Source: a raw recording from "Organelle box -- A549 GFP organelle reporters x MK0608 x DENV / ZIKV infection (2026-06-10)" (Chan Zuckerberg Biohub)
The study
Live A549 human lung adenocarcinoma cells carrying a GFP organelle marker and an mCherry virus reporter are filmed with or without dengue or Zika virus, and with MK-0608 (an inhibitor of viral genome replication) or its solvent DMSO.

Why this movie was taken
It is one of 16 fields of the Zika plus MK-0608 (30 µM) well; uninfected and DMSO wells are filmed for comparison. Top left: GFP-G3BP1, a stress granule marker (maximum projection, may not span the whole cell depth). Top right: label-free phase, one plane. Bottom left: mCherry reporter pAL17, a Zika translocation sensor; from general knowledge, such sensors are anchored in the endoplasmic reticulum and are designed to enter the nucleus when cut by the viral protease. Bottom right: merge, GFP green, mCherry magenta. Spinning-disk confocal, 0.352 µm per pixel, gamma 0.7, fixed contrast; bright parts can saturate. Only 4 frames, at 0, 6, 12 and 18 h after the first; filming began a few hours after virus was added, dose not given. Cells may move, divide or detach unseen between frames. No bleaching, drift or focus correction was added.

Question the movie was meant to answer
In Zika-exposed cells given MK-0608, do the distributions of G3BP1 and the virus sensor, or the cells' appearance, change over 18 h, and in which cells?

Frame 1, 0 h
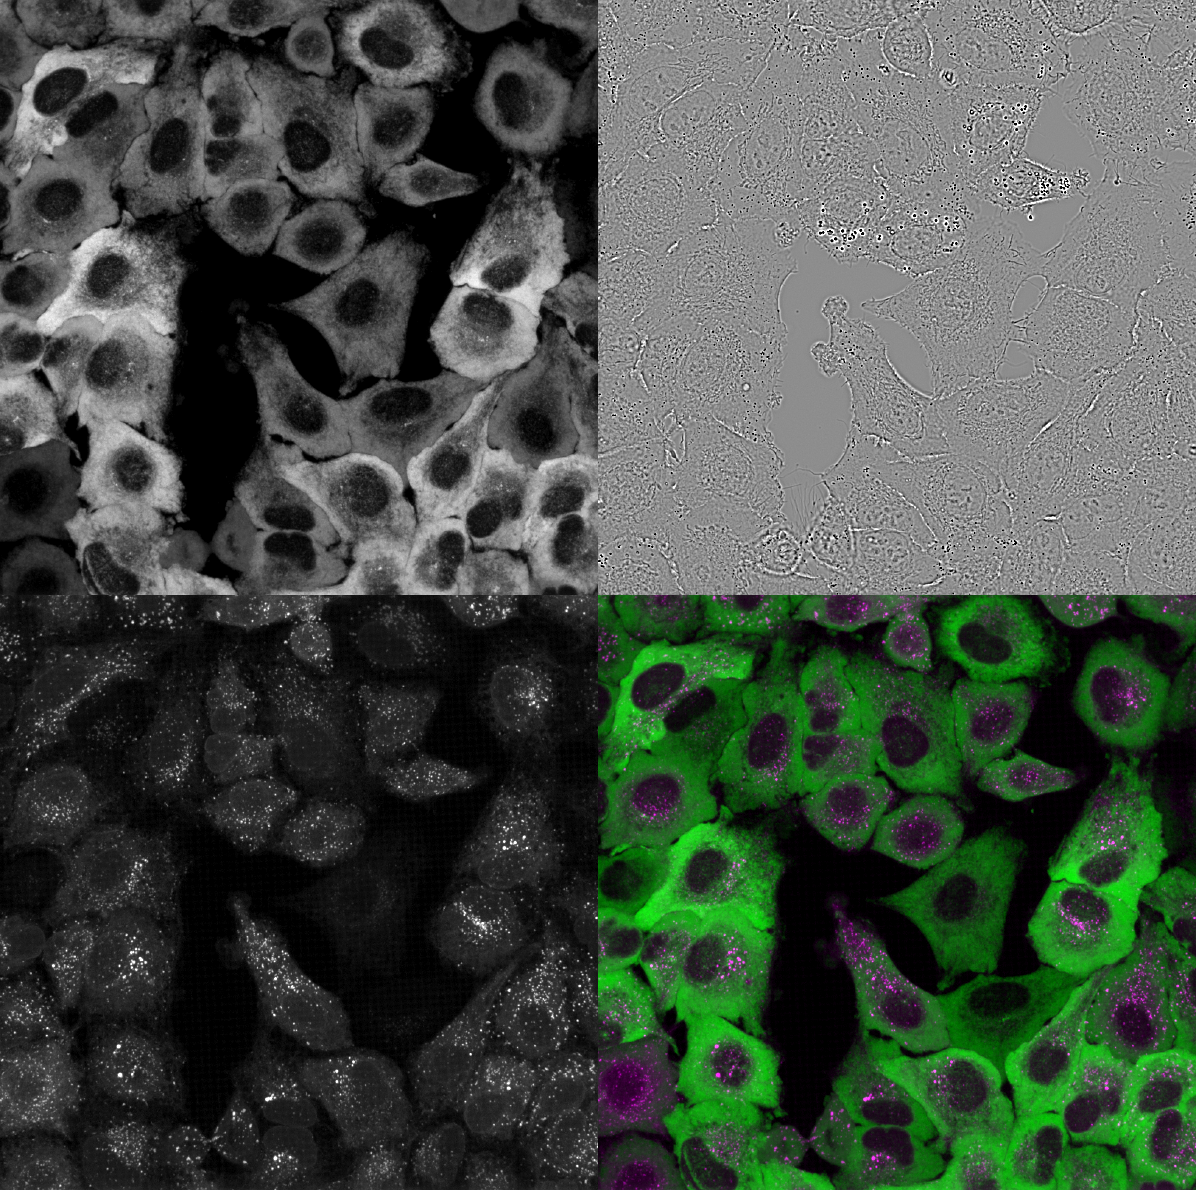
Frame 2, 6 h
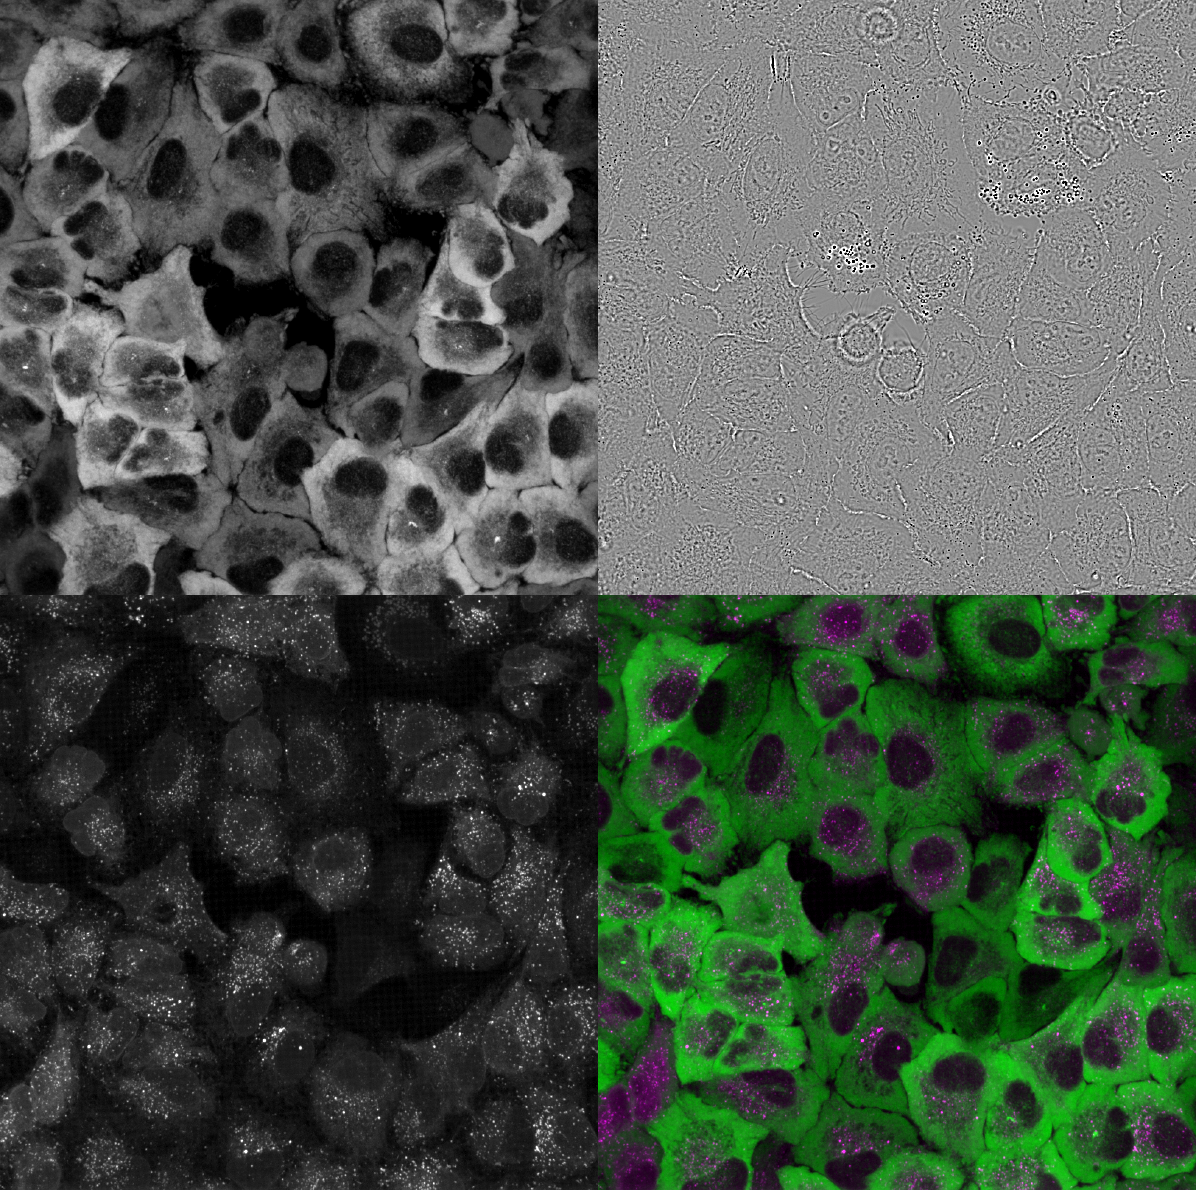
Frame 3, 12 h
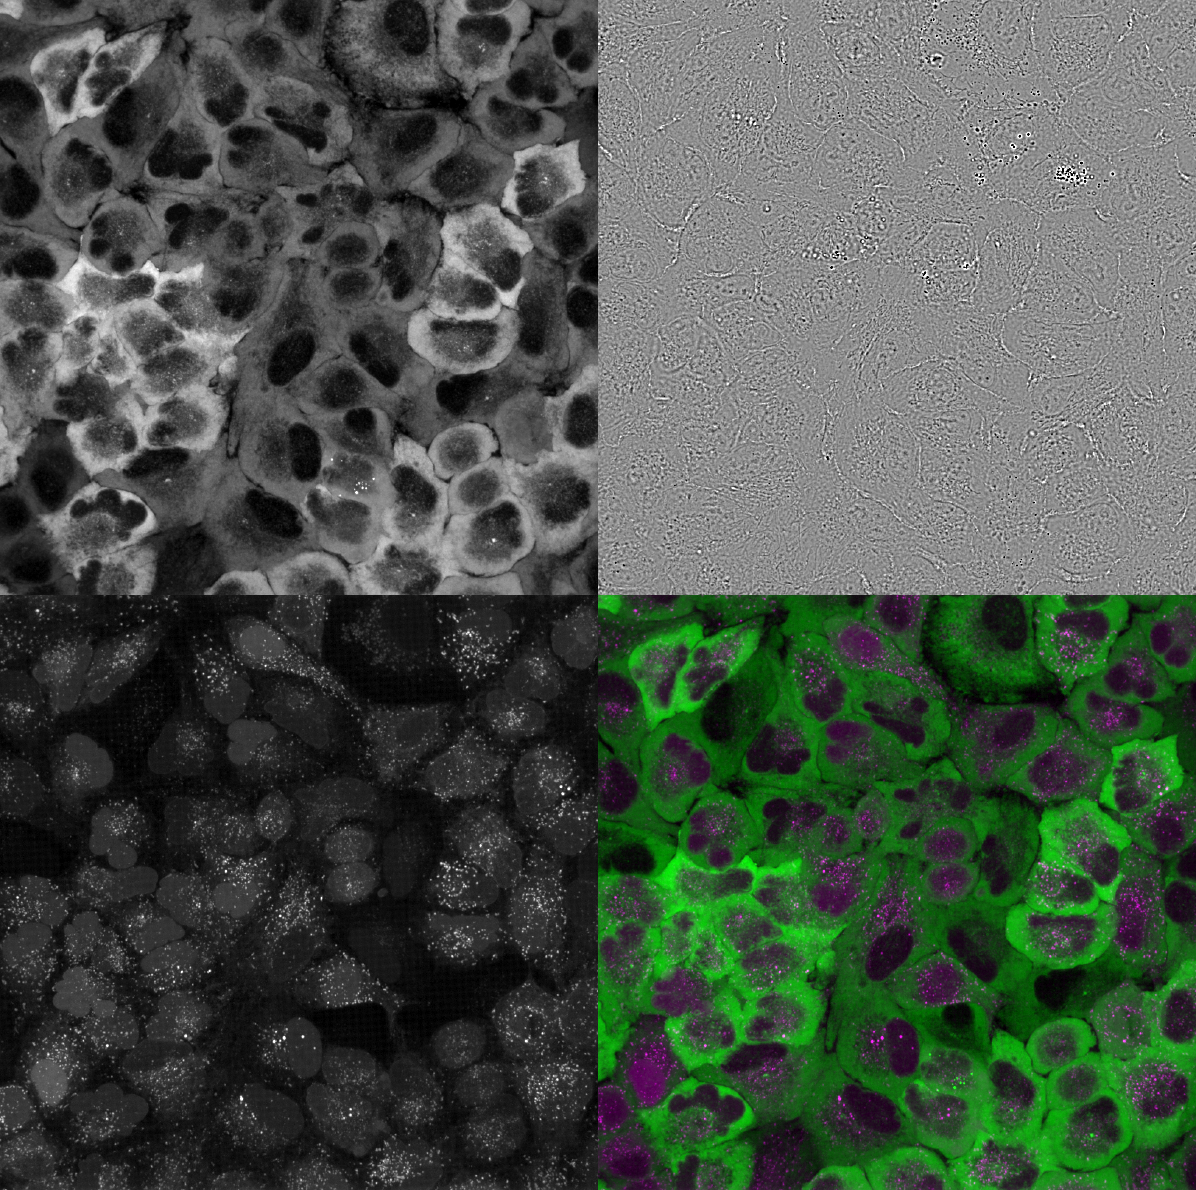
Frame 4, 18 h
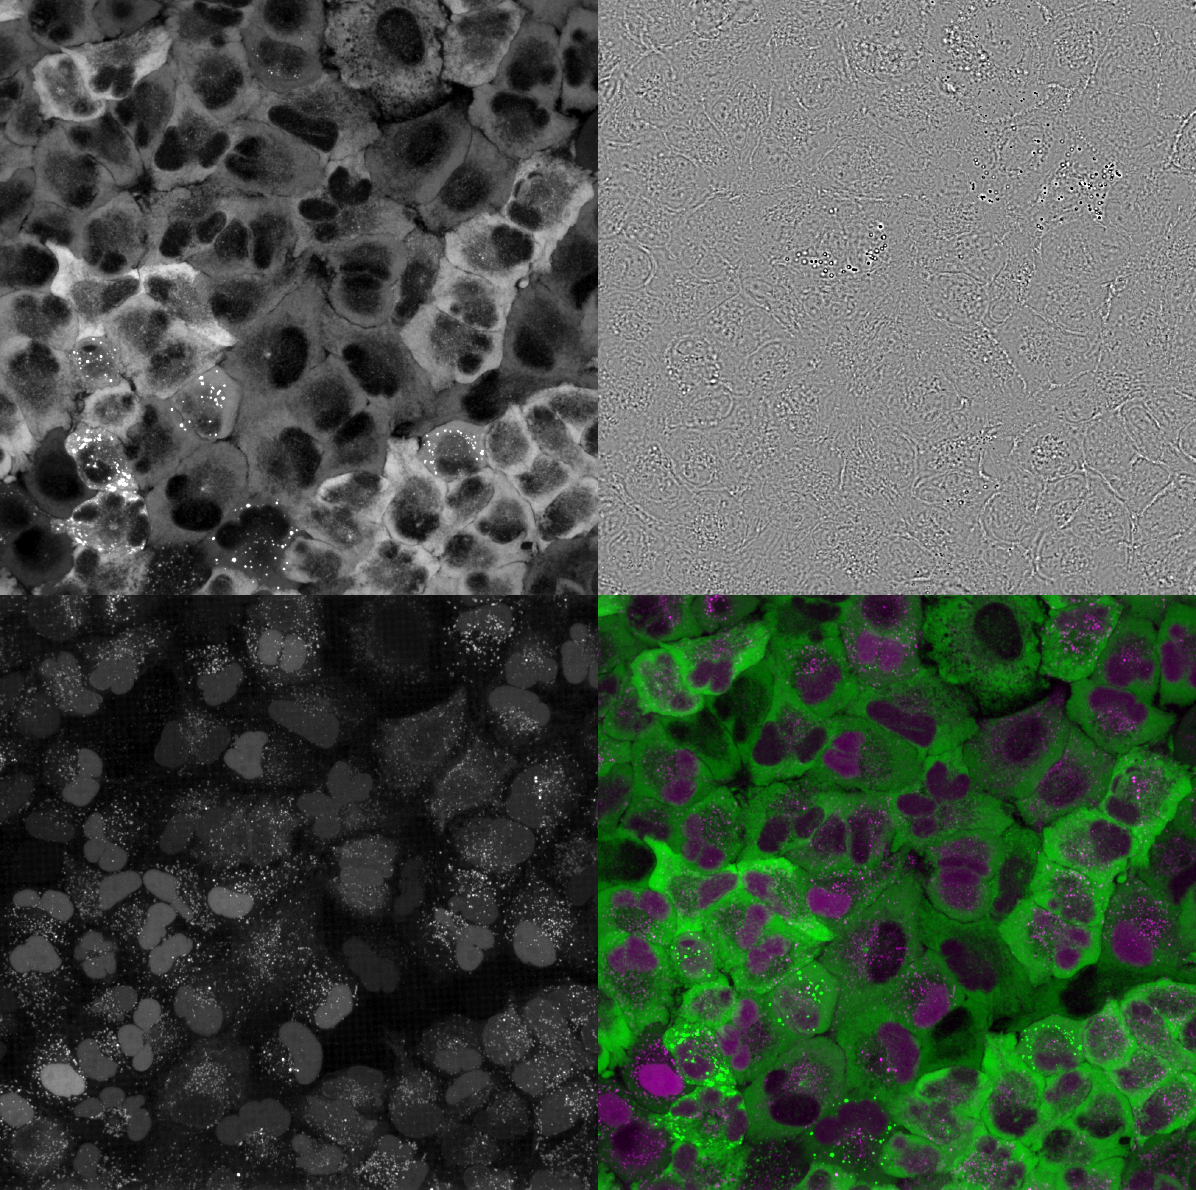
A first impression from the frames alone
The sensor enters nuclei late but widely despite MK-0608. The frames show smooth nuclear sensor near the uninfected level at 6 h, in about a third of nuclei at 12 h, and in about 60 per cent at 18 h, while diffuse cytoplasmic sensor falls and total signal barely changes. The notes put matched uninfected wells below 10 per cent. The sensor should enter the nucleus when viral protease cuts it, so cleavage is the likeliest reading. The course resembles the solvent-treated Zika wells about six hours earlier, which suggests the drug slows amplification without stopping it. Translation of genomes copied before the drug acted, or delayed conversion of the nucleoside to its active triphosphate, could also give a delay. Each condition is a single well.

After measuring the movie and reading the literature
Zika sensor enters nuclei late despite the antiviral
In one well of Zika-exposed cells given a drug that blocks copying of the viral genome, a red sensor of viral protease activity had still moved into 48 of 82 measured nuclei by 18 hours, roughly 7 to 11 hours later than in the infected well without the drug, while only 1 of 73 uninfected nuclei passed the same cut-off.

First, what could not be tested: there is no cleavage-resistant sensor, no viral protein or RNA stain, no replicate well, and no stated virus dose or drug-addition time. The movement of the sensor is seen; its cause is inferred.

Sensors of this class sit at the endoplasmic reticulum until the viral NS2B-NS3 protease frees the fluorescent part to enter the nucleus. In published A549 cells this happened 8-9.5 h after Zika infection, together with NS3 expression, and never in mock cultures.

In the main field, given MK-0608, the sensor entered nuclei late but widely: 0 of 23, 1 of 20, 13 of 30 and 23 of 37 measured nuclei passed the uninfected 95% level at 0, 6, 12 and 18 h. Nuclei brightened while the cytoplasm dimmed, and panel-wide signal rose only 6% after 6 h. A second field of that well ended at 25 of 45, after an unexplained 7 of 36 at the start. Uninfected fields ended at 0 of 42 with drug and 1 of 31 with solvent. Projection, saturation, bleed-through or crowding would have appeared in these controls. The 12 h share falls to about a tenth with a stricter cut-off; the 18 h result survives every cut-off tried.

Two details need correcting. The lag behind the solvent-treated Zika well is 7.4-11.0 h across four field pairs, not six; the drug well at 18 h is well below solvent at 12 h. The lower-left nuclei are stronger only at 18 h, on seven nuclei, and entry does not follow G3BP1 level across cells.

The best explanation is protease cleavage, with the drug slowing viral amplification but not stopping it. Incomplete inhibition is expected: in Vero cells the compound's virus-yield EC50 is near 10 µM, with a 1.7 log reduction at 22 µM, although 11 µM nearly abolished antigen in the same study. A well difference, late drug action, or protease made from earlier genomes could each contribute, and none is excluded. G3BP1 granules rise only at 18 h in the drug well, so they do not support earlier replication.

Few drug-treated nuclei look untouched at 18 h: 5 of 82 are at or below the uninfected median. That hints at delay in most cells rather than full protection of some, but needs tracked cells and replicate wells.

No paper accompanies the record. The nearest opened papers give the reporter's behaviour (PMC5850402) and the drug's partial effect (PMC4862633). Only their live combination, in one well, is new. Its practical value is a warning: this MK-0608 well should not be treated as free of viral protease activity at 18 h.

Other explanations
1. Well-to-well difference in virus dose, cell state or timing, not drug (0.25). For: single wells C6 and D6. Against: known drug activity; 0 h N/C alike (1.32 and 1.24), but that is before entry, so it does not test dose. Not excluded.
2. Late drug addition or slow conversion to triphosphate, so genomes copied beforehand supply protease (0.3, overlaps with the main explanation). Against: in Vero, 7DMA could be added until about 10 h post-infection without much loss of potency. Addition time here is unknown.
3. Incoming genomes alone, replication fully blocked (0.1). Against: positives rise from 21/56 to 48/82 between 12 and 18 h. Slow accumulation of protease from incoming genomes is not strictly excluded.
4. Cleavage-independent entry through damaged nuclear pores (NS2B-NS3 cleaves nucleoporins in the abstract of PMC7354628) or dying cells (0.06). Against: nuclear concentration exceeds cytoplasm 2- to 5-fold in many intact cells, which leak alone would not give. Cell death was not scored.
5. Drug toxicity or crowding (0.02). Against: the uninfected MK-0608 field crowds and has 0/42 positives at 18 h.
6. Imaging artefact (0.02). GFP is a maximum projection; how mCherry was projected is not stated. Projection can add cytoplasm above the nucleus, which raises apparent nuclear signal in crowded cells, but it would do so in the crowded uninfected field and would not clear the cytoplasm. Saturation is 0.05% of pixels or fewer; GFP is dark in nuclei, so bleed-through fails. Downsizing and gamma were common to all movies; gamma was inverted. The four-frame excerpt cannot make the change but limits timing to 6 h steps and prevents cell tracking.

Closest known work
Nearest, opened: PMC5850402: A549 cells with an ER-located Zika NS4B-NS5 reporter; GFP enters nuclei at 8-9.5 h, with NS3 expression, not in mock cells; needs active protease. Same cell line, virus and readout principle. Differs: no polymerase inhibitor in the passages read; drug screening named as a future use.
PMC4862633 (opened): 7DMA (MK-0608) against Zika in Vero, incomplete near 20 µM, time-of-addition data. Same drug and virus. Differs: bulk RNA, antigen and CPE rather than live per-cell sensing.
PMC9640912 (opened): FlavER reporter, entry from about 8 h in dengue, cut by Zika protease. No polymerase inhibitor found in the passages read.
PMC12928577 (opened): MK-0608 active against dengue in A549 and other cells, fixed antigen count at 24 h.
PMC7354628 (not opened; abstract): nucleoporin cleavage, basis for a rival.
Left as new: only the live time course of such a sensor under MK-0608 in one well, with a delay of about 7-11 h. I did not find this in print in nine searches of the open literature.

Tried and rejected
Unfiltered masks with gaps and fragments, replaced by filters and sensitivity tests. A smooth-blob area metric outlined whole cells in controls too. G3BP1 level as driver: no correlation. A simple six-hour shift. Using lobed nuclei and G3BP1 granules as evidence for replication: withdrawn. Lobed nuclei also occur in uninfected fields and were not measured; GFP spot counts rise only at 18 h in the drug well (main 118, 91, 118, 206; D6_8 131, 118, 39, 212), so they do not accompany the 12 h entry, though they rise to 417-562 in DMSO and not in uninfected fields. Cells were not tracked between frames.

